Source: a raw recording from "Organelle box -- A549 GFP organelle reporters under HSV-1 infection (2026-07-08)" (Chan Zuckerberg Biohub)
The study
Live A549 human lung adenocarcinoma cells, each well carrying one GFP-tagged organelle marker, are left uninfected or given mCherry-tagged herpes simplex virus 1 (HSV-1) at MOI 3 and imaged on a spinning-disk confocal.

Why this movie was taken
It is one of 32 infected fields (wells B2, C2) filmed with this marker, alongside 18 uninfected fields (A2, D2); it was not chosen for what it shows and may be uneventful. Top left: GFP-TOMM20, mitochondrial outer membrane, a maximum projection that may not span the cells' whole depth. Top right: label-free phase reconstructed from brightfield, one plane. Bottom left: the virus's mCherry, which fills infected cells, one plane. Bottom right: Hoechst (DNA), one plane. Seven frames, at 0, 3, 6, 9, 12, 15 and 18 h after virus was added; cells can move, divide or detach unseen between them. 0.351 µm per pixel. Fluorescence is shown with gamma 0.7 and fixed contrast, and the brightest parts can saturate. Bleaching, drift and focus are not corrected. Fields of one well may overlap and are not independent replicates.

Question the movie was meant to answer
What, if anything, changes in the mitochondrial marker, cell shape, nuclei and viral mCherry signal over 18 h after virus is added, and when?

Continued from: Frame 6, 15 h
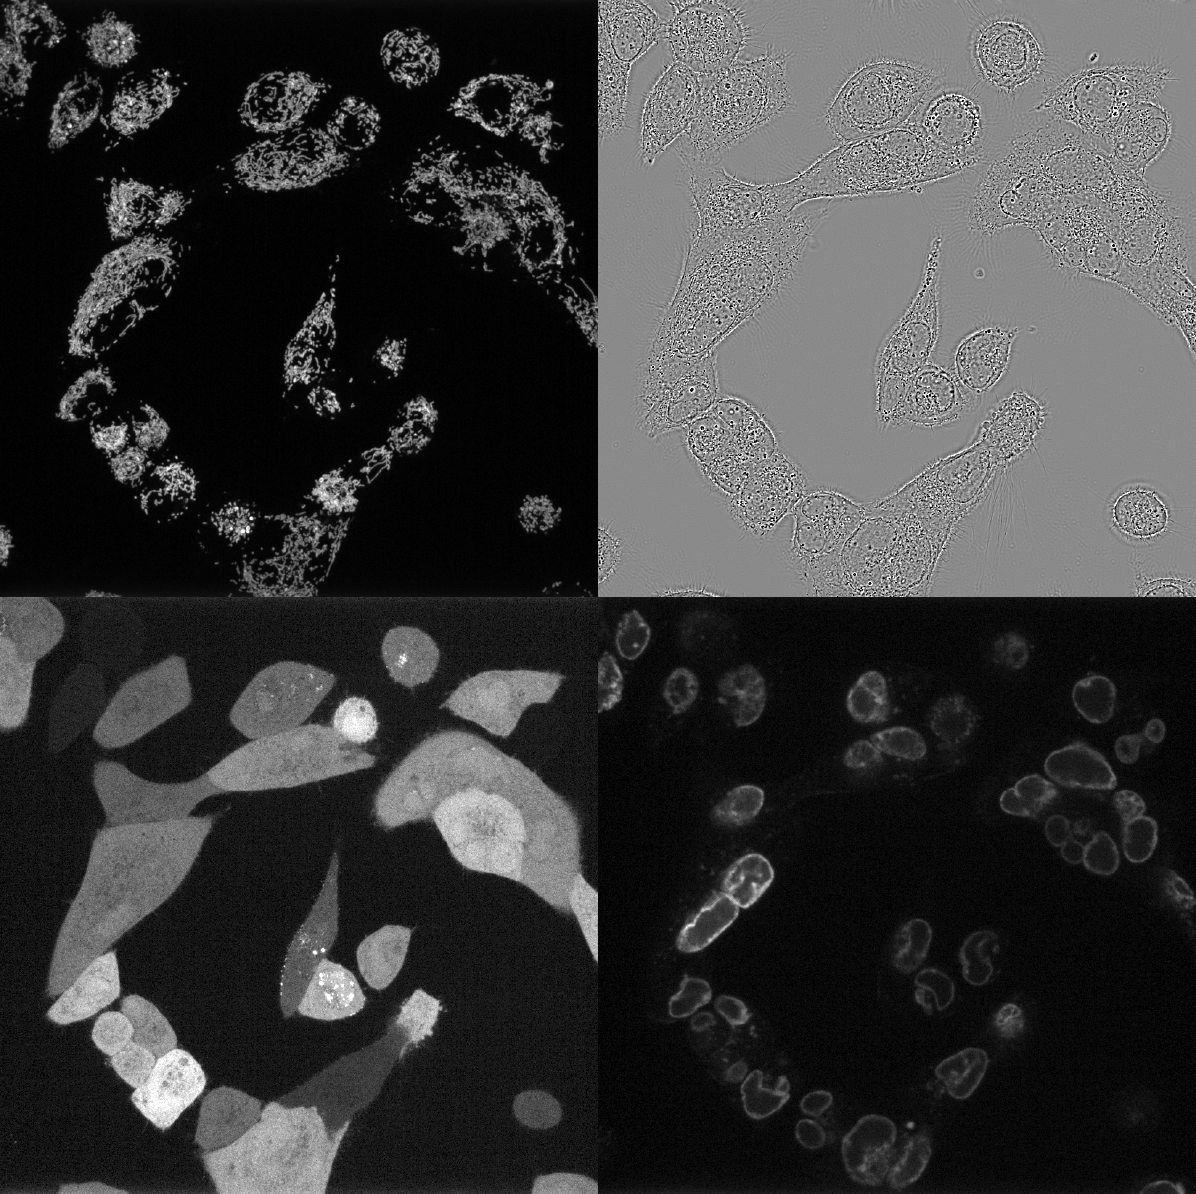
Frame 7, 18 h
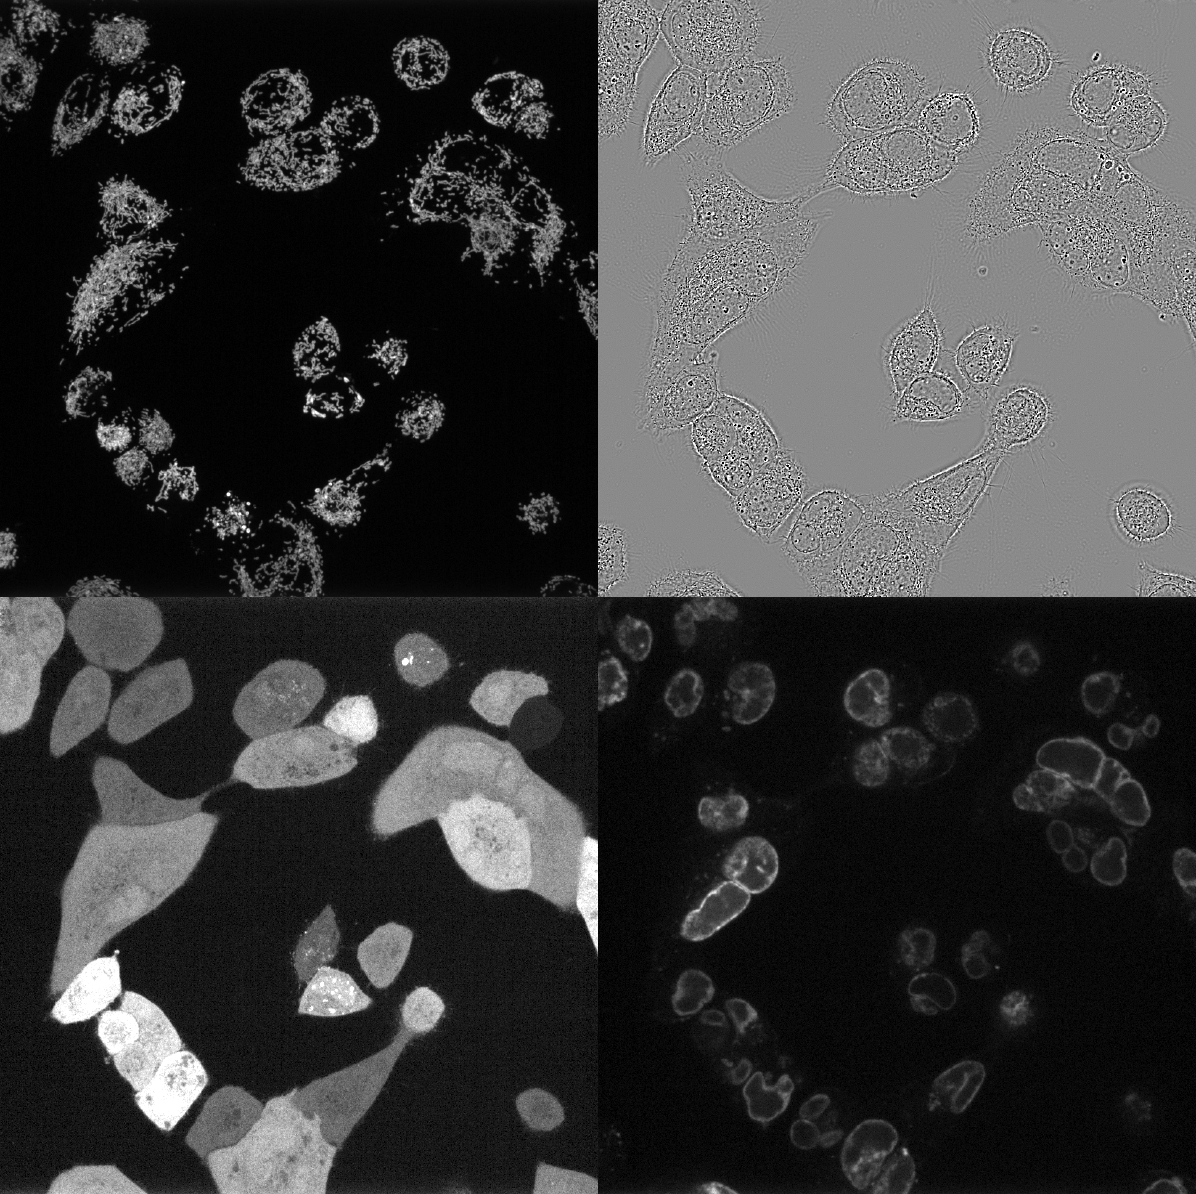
HSV-1 gene expression now reaches the last holdouts. The two upper-left cells with only a trace at 15 h now carry clear mCherry, while the rounded cell at the upper right is still faint. Lower-left cells climb until parts saturate the display, so expression is still building rather than levelling off, and the 18 h spread in brightness partly reflects different start times.

Cells continue to retract: the spindle-shaped tongue cell shortens to a compact body, and the cell above the gap pulls in, leaving only a thin tether to its left neighbour. Weakening adhesions and actomyosin tension probably drive this, without visible lysis.

In the broad right-hand area, several rimmed nuclei have gathered edge to edge within even mCherry, strengthening the case for fusion there; the brighter cell beside them keeps its boundary.

TOMM20 persists as short pieces, drawn closer to nuclei on the right, with slightly more free ends per unit length than in uninfected fields at 18 h. Bright globules remain in the small cell beside the lower area and now appear in a tongue cell, so some mitochondria there are probably swollen or clumped.

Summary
HSV-1 takes over these A549 cells asynchronously: viral gene expression, reported by mCherry, starts cell by cell, and nuclei, mitochondria and adhesion change around it. mCherry is at background at 0 h and a bare trace in one cell at 3 h; by 6 h a few cells express it, by 9 h many do, and it is still rising at 18 h. TOMM20-marked mitochondria lengthen over 0-6 h, before most cells show mCherry, probably through fusion outpacing division. Three infected fields share this and three uninfected fields do not, so it belongs to the virus or its inoculum rather than to handling. Long tubules last to 9 h in some areas; by 12 h short pieces prevail, and they persist to 18 h without wholesale TOMM20 loss. From 9 h chromatin increasingly forms rims around dim nuclear interiors, consistent with viral replication compartments displacing host DNA, though no viral DNA or protein marks them here. Cells retract from 3-6 h onward, some before detectable mCherry, and one re-spreads at 9 h. No lysis is visible.

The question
The movie, with uninfected fields for comparison, answers this largely. mCherry is first traceable at 3 h, sparse at 6 h, widespread at 9 h and nearly universal at 18 h. Chromatin rims appear convincingly in several cells at 9 h and in most by 15-18 h; in the uninfected field examined closely at 12 and 18 h, nuclei stay textured. Mitochondrial ends per unit length fall about 30% by 6 h, regain the 0 h level by 12 h and end slightly above uninfected fields (14.4 against 12.6-13.3 per 100 pixels of network), so early elongation separates infected from uninfected cells better than late fragmentation does. The infected sheet retracts while uninfected sheets spread and fill their gaps. Mean TOMM20 brightness falls about a third, against 16-21% uninfected, so bleaching or a similar shared loss explains part of it. Mechanism remains unresolved, inoculum effects are not excluded, and three-hour gaps weaken cell tracking.

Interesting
1. Infected cells may fuse. A left-hand pair shares even mCherry with adjoining nuclei from 12 h, an elongated cell above the gap holds two nuclei from 9 h after a neighbour disappears, and on the right rimmed nuclei gather edge to edge by 18 h. A sharp boundary around one right-hand cell excludes it. HSV-1 syncytia are usually linked to mutations in a few viral genes (PMC5962101), so confidence is moderate at most; mixing differently labelled cells, with membrane staining or blocked viral gB, would test it.

2. Mitochondria elongate before they shorten. Other work reports both outcomes: elongated, branched mitochondria (PMC9262197) and fragmentation (PMC8609356). Here they follow one another, with the long phase largely preceding visible mCherry. The sequence is well supported, its cause is not; inactivated virus and finer time steps would separate entry, inoculum and viral gene expression.

3. Some cells delay expression until 12-18 h beside bright neighbours, and one is still faint at 18 h. They may have received less virus, resisted it, or been infected by neighbours. The delay is well supported, its cause is not. Blocking secondary spread, imaging more often and counting incoming genomes would separate these. By contrast, the early thinning of dense granules in several cells also occurs in uninfected cells, and granules persist at 6 h in another infected field, so it is not clearly viral.

